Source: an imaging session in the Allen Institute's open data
# Four waves per flash in the visual cortex of a mouse that never answered

For an hour, a head-fixed mouse ran on a disc while striped patterns flashed in front of it. A prompt lick after a change of pattern would have earned water. It had 324 such chances and took none. Yet its primary visual cortex marked nearly every change, and its legs often hesitated.

That failure leaves an unusually clean view of the circuit: thousands of identical flashes, a steadily running animal, and almost no licking. Each flash turns out to set off four waves of activity, led by different neurons. Fast cells, commonest about 250 µm down, answer first. Slow cells throughout the column follow about a tenth of a second later. A third wave, again strongest near 250 µm, comes when the pattern vanishes. Then, on the blank screen, deep cells that had fallen quiet come back, in a combination that reveals which pattern was just shown.

## The circuit and the experiment

Primary visual cortex (V1) receives the eye's signals from the thalamus, mainly in layer 4 and the bottom of layer 3. Layers 2 and 3 recombine them for other cortical areas, and layer 5 sends output to the rest of the brain. Layer 1, at the surface, holds a sparse set of inhibitory neurons.

This three-month-old female mouse carried a fast calcium indicator, jGCaMP8s, concentrated in the cell bodies of excitatory and inhibitory neurons alike. The recording covers 2,880 neurons in a column 400 µm wide, at eight depths from 46 to 326 µm, each imaged 9.5 times a second. Response sizes are percent changes in fluorescence. The flashes fell at varying moments in the imaging cycle, so average responses resolve time much more finely than single images do.

The mouse was at an early stage of the Allen Institute's change-detection training. A stationary grating appeared for 250 ms, followed by 500 ms of grey, 4,801 times. After about twelve flashes it turned by a right angle. There were four gratings, at 0°, 90°, 180° and 270°. Those half a turn apart share an orientation, and I call them twins. The cells treat twins as if their light and dark stripes were swapped, which I assume they were.

The first five changes, and every eleventh after that, came with free water. The mouse ran 97% of the time, at a median of 32 cm/s. Every measurement below comes from this one session, and other work is named as such.

## 1. Neurons take turns within each flash

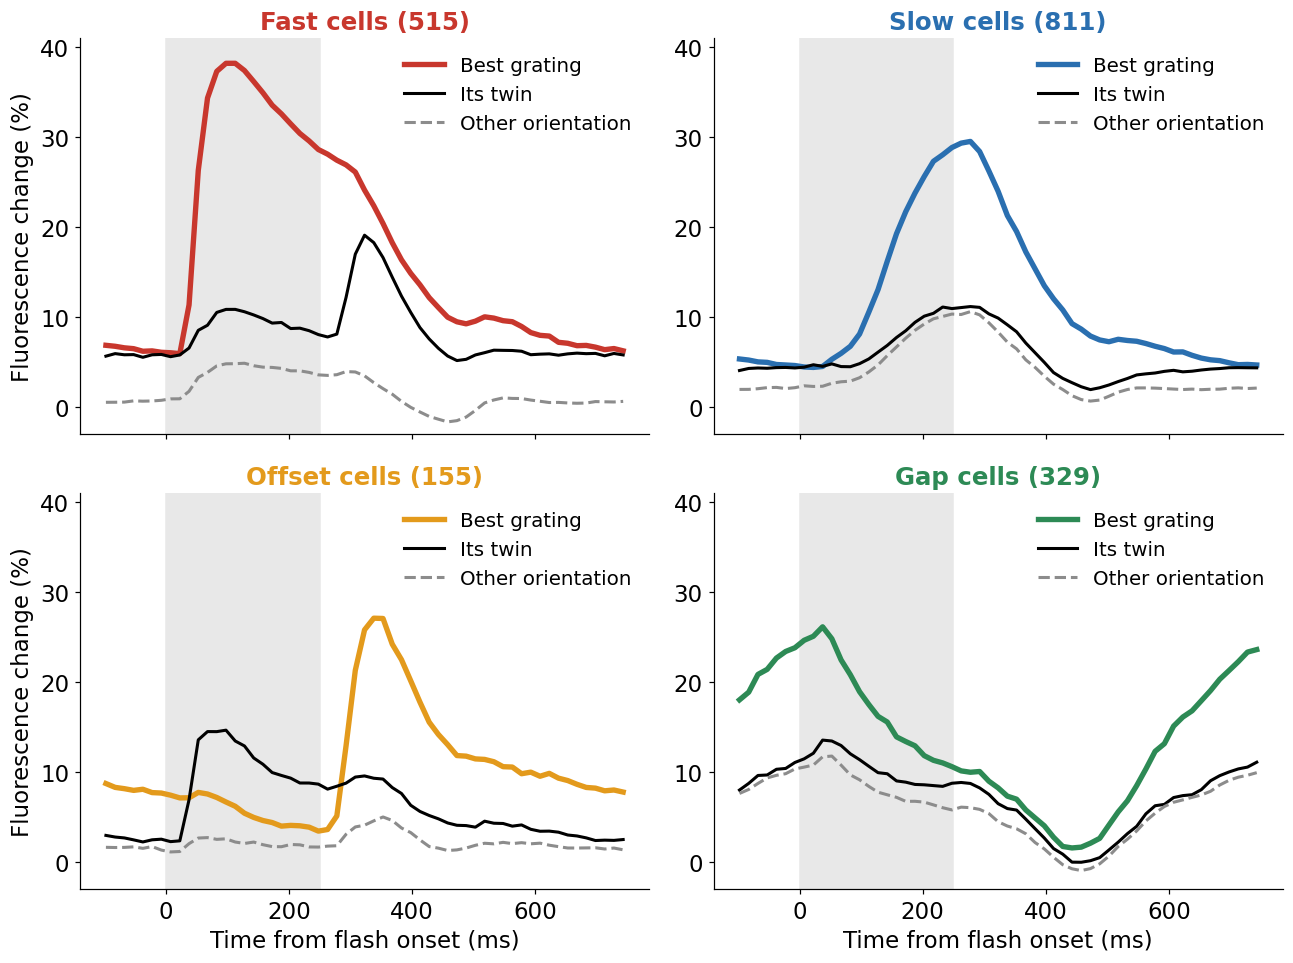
*Average responses to repeated flashes (shaded), from trials other than those that defined the groups.*

Most neurons cared which grating was on the screen: 86% distinguished among the four, against none when the labels were shuffled. A strong response, meaning a rise of more than 8%, appeared in 63% of neurons. These fall into four groups according to when they rose most.

Fast cells, 18% of all neurons, reached half their peak a median of 53 ms after the grating appeared. They were already fading while it was still on. Slow cells, 28%, barely moved for the first 80 ms, reached half their peak at 153 ms, and climbed until the grating vanished. Offset cells, 5%, jumped when it disappeared. Gap cells, 11%, fell during the flash and rose late in the grey.

Timing was repeatable. Of the cells that responded strongly in both halves of the trials, 92% belonged to the same group in each. It also depended on the grating: only 61% of cells strongly driven by a second grating kept their group for it. The groups are regions of a continuum, and need not be cell types. Onset times formed a sharp peak near 40 ms and a broad hump near 150 ms, with many cells in between.

Fast cells are quick enough to be driven directly by the thalamus. Slow cells probably wait for excitation to build within the cortex, or for an early burst of inhibition to fade. A slower class of thalamic input could also produce their delay.

## 2. The first wave is strongest about 250 µm down

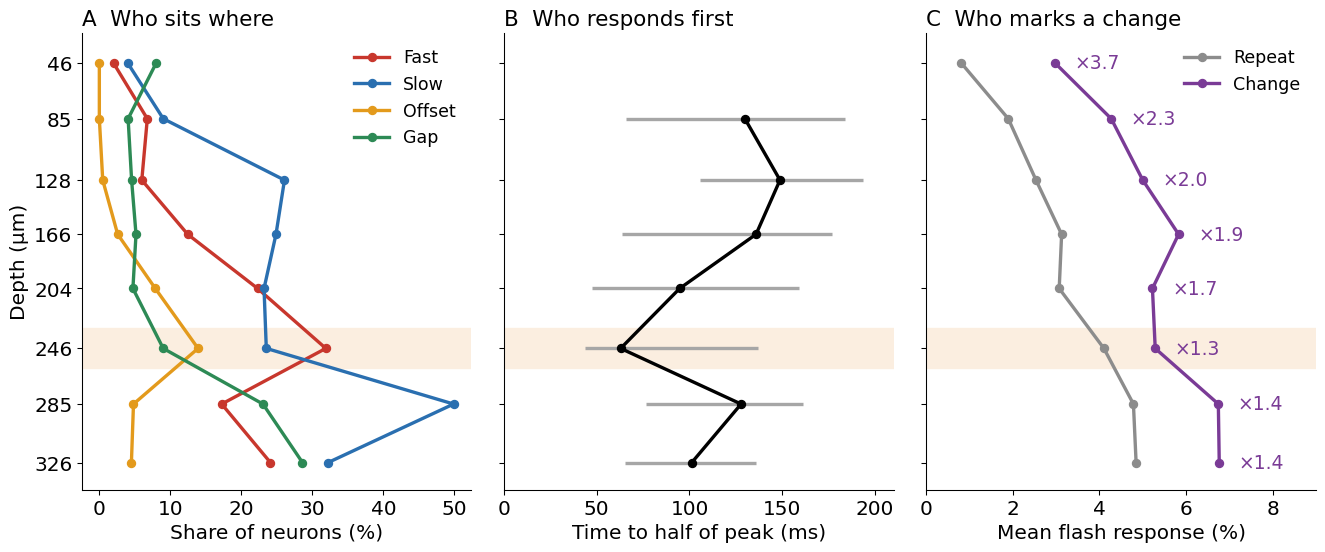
*The shaded band marks the fastest depth. Panel B shows medians and the middle half of the cells driven by flash onset. Panel C belongs to finding 6.*

Strong responses became more common with depth, from 20% of neurons at 85 µm to 95% at 285 µm. O'Herron and colleagues (2020, eNeuro) reported a gradient in the same direction.

Speed followed a different profile. At 246 µm, fast and offset cells made up 46% of neurons, and the median cell driven by flash onset reached half its peak in 63 ms. At 128 µm, they made up only 6%, and the median was 149 ms. These two depths were scanned at the same instant, so a clock error cannot explain the difference.

The surprise lay just beneath this fast band. At 285 µm, only 39 µm deeper, the median doubled to 128 ms, and half of all neurons were slow cells. At 326 µm it shortened again, to 101 ms. The same profile appeared in each half of the imaged field, and in fluorescence uncorrected for background glow.

These medians mostly reflect the mix of fast and slow cells, and the band has soft edges. It held only 30% of all fast cells, although about 70% of the very quickest, those under 50 ms, lay at 204 or 246 µm. Repetition also sharpened the contrast: on the first flash of a new grating, the share of fast cells at 128 µm tripled to 18%.

The fast band probably marks where thalamic axons drive cells hardest, in layer 4 or at its upper border. Its position among the layers is a guess, because no anatomical marker was available. Cell bodies at 326 µm were larger than those just above (15 against 13 µm across) and sparser, which hints at the top of layer 5. If so, the middle of this column has two tiers: a quick upper one, and a slower one beneath it in which almost every cell responds.

## 3. Fast cells read one grating's disappearance as its twin's arrival

Fast cells were very particular about where the stripes fell. The twin of their best grating evoked only 14% as large an onset response, about as little as the wrong orientation did. But when that twin disappeared, many of them fired.

In 72% of fast cells, the largest offset response followed the twin, where chance would give 25%. About half rose by more than 5% at that moment. On average, the offset response was a third the size of the best onset response. It was just as quick: half its peak came 47 ms after the grating vanished, against 48 ms for the average onset response. Offset cells showed the mirror image, with 74% giving their largest onset response to the twin. Fast and offset cells therefore look like one family with different balances of the two responses.

The likely reason is simple. When a dark stripe returns to grey, that patch of screen brightens, just as it does when a light stripe appears. A neuron that reports local brightening and darkening should answer both events, as the classical simple cell does. In cats and monkeys such cells have push-pull wiring, with opposite contrasts exciting and inhibiting them, but rodents appear to lack that arrangement (see Kremkow and colleagues, 2016, Frontiers in Neural Circuits). Here the response could simply be inherited from the thalamus. Each flash thus gives this circuit two pictures, the grating and then its negative.

One might expect slow cells to be the next textbook stage, complex cells that keep orientation and ignore stripe position. As a group they were not. The twin evoked 29% of their best response, and the other orientation 33%. The second wave was less selective than the first, but it still depended heavily on where the stripes lay.

## 4. Sometimes the whole column reports the wrong twin

The population's response to a single flash nearly always identified the grating. Across 3,713 repeated flashes, a readout trained on other trials never mistook the orientation. It never confused 90° with 270° either. All 108 of its errors were swaps between 0° and 180°, making up 5.8% of those flashes.

These errors were orderly. During a swap, fast cells tuned to the grating actually on the screen rose by 9% instead of their usual 29%. Those tuned to its twin rose by 26% instead of 6%. The upper and lower parts of the column slipped together: when the deep cells reported the wrong twin, the upper cells did so 83% of the time, against 3% otherwise. Swaps came in runs. They affected 21% of these flashes when the mouse moved at less than 20 cm/s, and 2.5% when it ran faster than 30 cm/s.

Swaps were the far end of a continuous slide. The activity patterns evoked by 0° and 180° formed a ring, with the twins on opposite sides, and 13% of flashes landed nearer the wrong side. Those evoked by 90° and 270° stayed in two separate clusters.

The probable cause is the eye. Head-fixed mice make rapid eye movements almost entirely in the horizontal direction (Zahler and colleagues, 2021, eLife). A sideways shift slides a vertical grating gradually into its twin on the retina, and leaves a horizontal grating unchanged. If 0° and 180° were the vertical pair, that would explain both the ring and why only they slipped. It remains a guess, since neither eye position nor the images were available. It suggests that some apparent cortical noise is a faithful report of a shifted image.

## 5. Deep cells fill the gap with a trace of the last grating

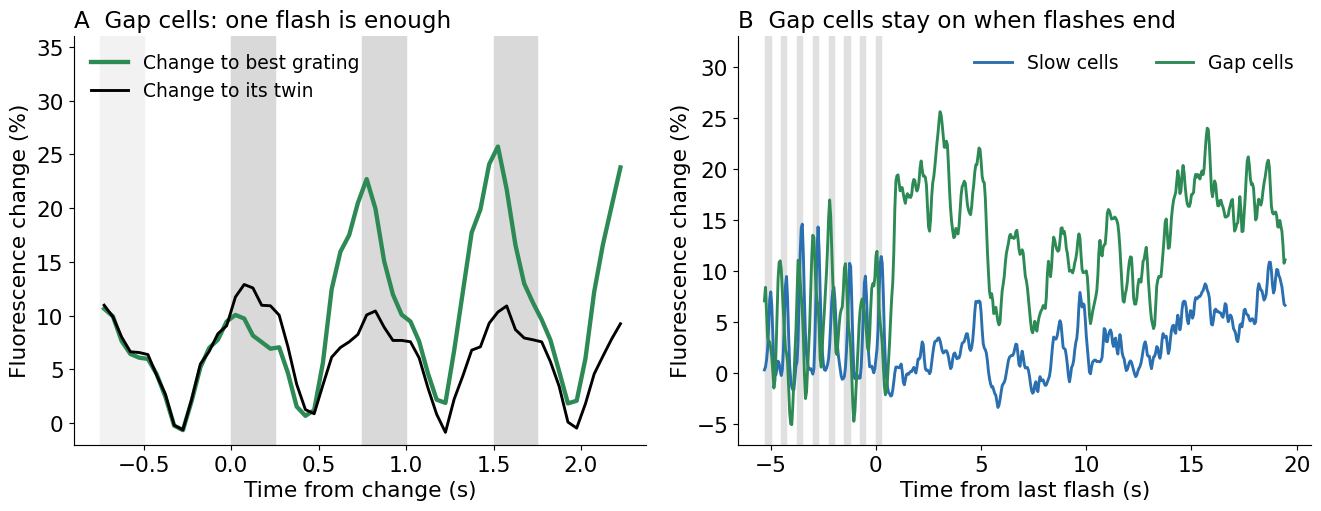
*A: gap cells around a change of grating. B: the end of the session, a single event. Shading marks flashes.*

Gap cells made up 25% of neurons at the two deepest levels, and 5% between 85 and 204 µm. They reached their lowest point about 200 ms after the grating vanished, and then climbed until the next one arrived. Because this is a fresh rise, it cannot be leftover calcium from the flash.

The climb depended on what had just been shown. It averaged 20% after a cell's best grating and 10% after the others, and 79% of gap cells were selective in this way. Their rise alone identified the preceding grating in 88% of single gaps, where chance is 25%. Fast and slow cells carried this information during the grey at least as well. One flash of a new grating was enough: gap cells then rose by 17% if it was their best and 6% if it was the twin.

A ramp before a predictable event looks like anticipation, but two observations lean toward a plainer reading. First, during that first flash, the grating that produced the larger later rise left them less active than its twin did, in 62% of cells, where chance is 50%. Second, when the flashes ended for good, gap cells did not peak at the expected time and then fall silent. They averaged 14% above baseline over the remaining 20 seconds, compared with 6% during the last minute of flashes. That happened only once, and the mouse also slowed. However, they were also the most active group before the session's first flash, while it was running fast.

Gap cells are therefore probably spontaneously active neurons that gratings suppress, and they may rebound most after the grating that suppresses them most. A negative afterimage inherited from the retina or thalamus could do the same.

In trained mice, Garrett and colleagues (2020, eLife) found ramps between flashes in VIP interneurons, an inhibitory class, but rarely in excitatory cells of layers 2 and 3. A quarter of all deep neurons is far too many to be VIP cells, so many of these are probably excitatory. Their ramps occur in a mouse that is not performing the task at all.

## 6. A change stands out most near the surface, and for one flash only

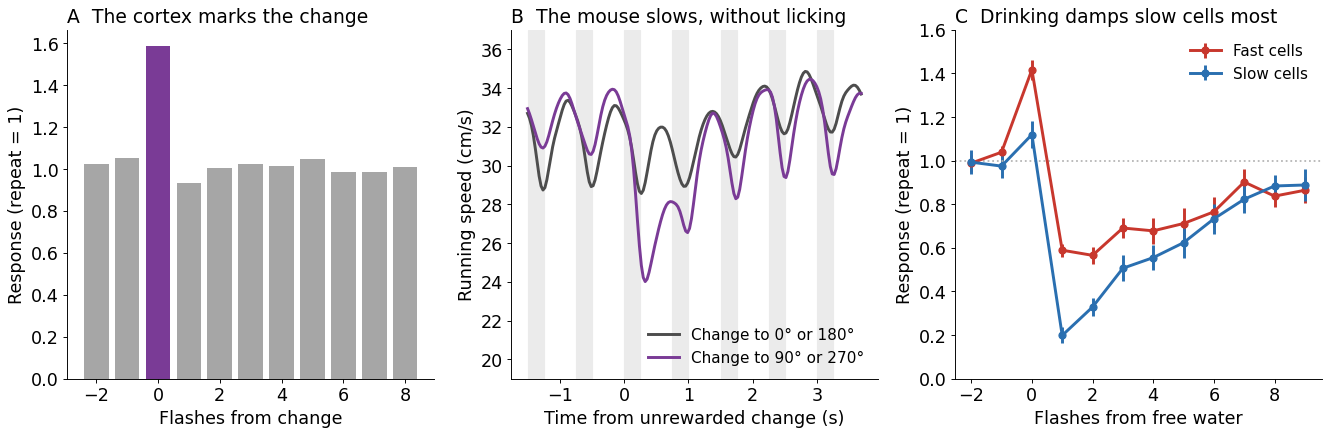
*A: mean response of all neurons around unrewarded changes. B: running around unrewarded changes, with flashes shaded. C: responses around 32 deliveries of free water, with standard errors.*

The first flash of a new grating evoked 1.58 times the population response of its later repeats. The second evoked 0.93 times, and from the third onward the response was level. A quarter of neurons responded reliably more to changes, and 3% reliably less. Within 140 ms of flash onset, the population held enough information to detect 93% of changes, with 4% false alarms.

The advantage for a change was 1.3 times in the fast band and 1.4 below it. It grew steadily toward the surface, reaching 2.0 at 128 µm and 2.3 at 85 µm. The 50 cells at 46 µm, presumably layer 1 interneurons, hardly answered repeats and reached roughly 3.7, with five cells supplying nearly half the increase. These ratios largely reflect how weakly upper cells responded to repeats. In absolute terms, a change added about 2 to 3 percentage points at every depth except the fast band, where it added 1.2.

The fast band and the cells below it thus report mostly what is on the screen, while the upper layers emphasise what is new. Synapses that weaken with use would produce this pattern if each relay added its own weakening. Hu and colleagues (2021, PLoS Computational Biology) showed that such synaptic depression can model both neural responses and behaviour in a natural-image version of this task. Here the change signal was present without a single correct report.

The hour altered little. The mean response to repeats fell by 22% between the first and last ten minutes, although an 11% dimming of the tissue makes the cause uncertain. The advantage for changes held, at 1.6 early and 1.7 late. Activity patterns from the first ten minutes still identified 98% of gratings in the last ten.

## 7. The change reaches the legs but not the tongue

The mouse was not indifferent to water. It drank promptly after 36 of 37 free deliveries, and its delay to the first lick shortened from about 0.43 to 0.25 s over the hour. Nor was it ignoring the screen, because its speed dipped by about 3.6 cm/s with each flash.

After an unrewarded change it slowed by a further 3.4 cm/s on average, while ordinary repeats produced no such extra slowing. The hesitation was lopsided. It measured 5.8 ± 0.7 cm/s for changes to 90° or 270°, and only 0.9 ± 0.6 cm/s for changes the other way (mean ± standard error).

This patch of cortex does not explain the asymmetry, since all four gratings had a change advantage of 1.5 to 1.8. Nor did the hesitation create the cortical signal. The advantage was still 1.58 on the 104 changes after which the mouse did not slow. For a given grating, larger responses went with slightly greater slowing (correlation 0.18), but the link faded to 0.06 after allowing for prior speed and time in the session.

So the information was present in V1, and at least one direction of change influenced movement. The missing step probably lay downstream, in linking a change to a lick. The hesitation may be an orienting reflex or an early trace of learning, and one session cannot separate the two.

## 8. Drinking weakens the second wave most

When water arrived, the mouse slowed to about 4 cm/s and licked. Over the next two flashes, fast cells kept 58% of their usual response and slow cells only 26%. Slow cells lost more at every depth from 128 to 326 µm. Both groups recovered most of their response over about six seconds, as running resumed. Overall, 26% of neurons became reliably less active and 5% more active. The weakened population still identified the grating on 97% of these flashes.

Running is known to strengthen responses in mouse V1 (see Ayaz and colleagues, 2013, Current Biology), and stopping explains about half of this loss. When the mouse slowed to the same pace without water, fast cells kept 78% and slow cells 54%, counting both twins because swaps were common then. Drinking therefore seems to cost both groups something extra, though these spontaneous pauses supplied only 45 flashes, and changes in the pupil or eyelid could contribute.

If slow cells depend on amplification within the cortex, their greater loss in both situations is the expected result. A loss of drive would be magnified in the second wave, while the first continues to pass on what the eye sees.

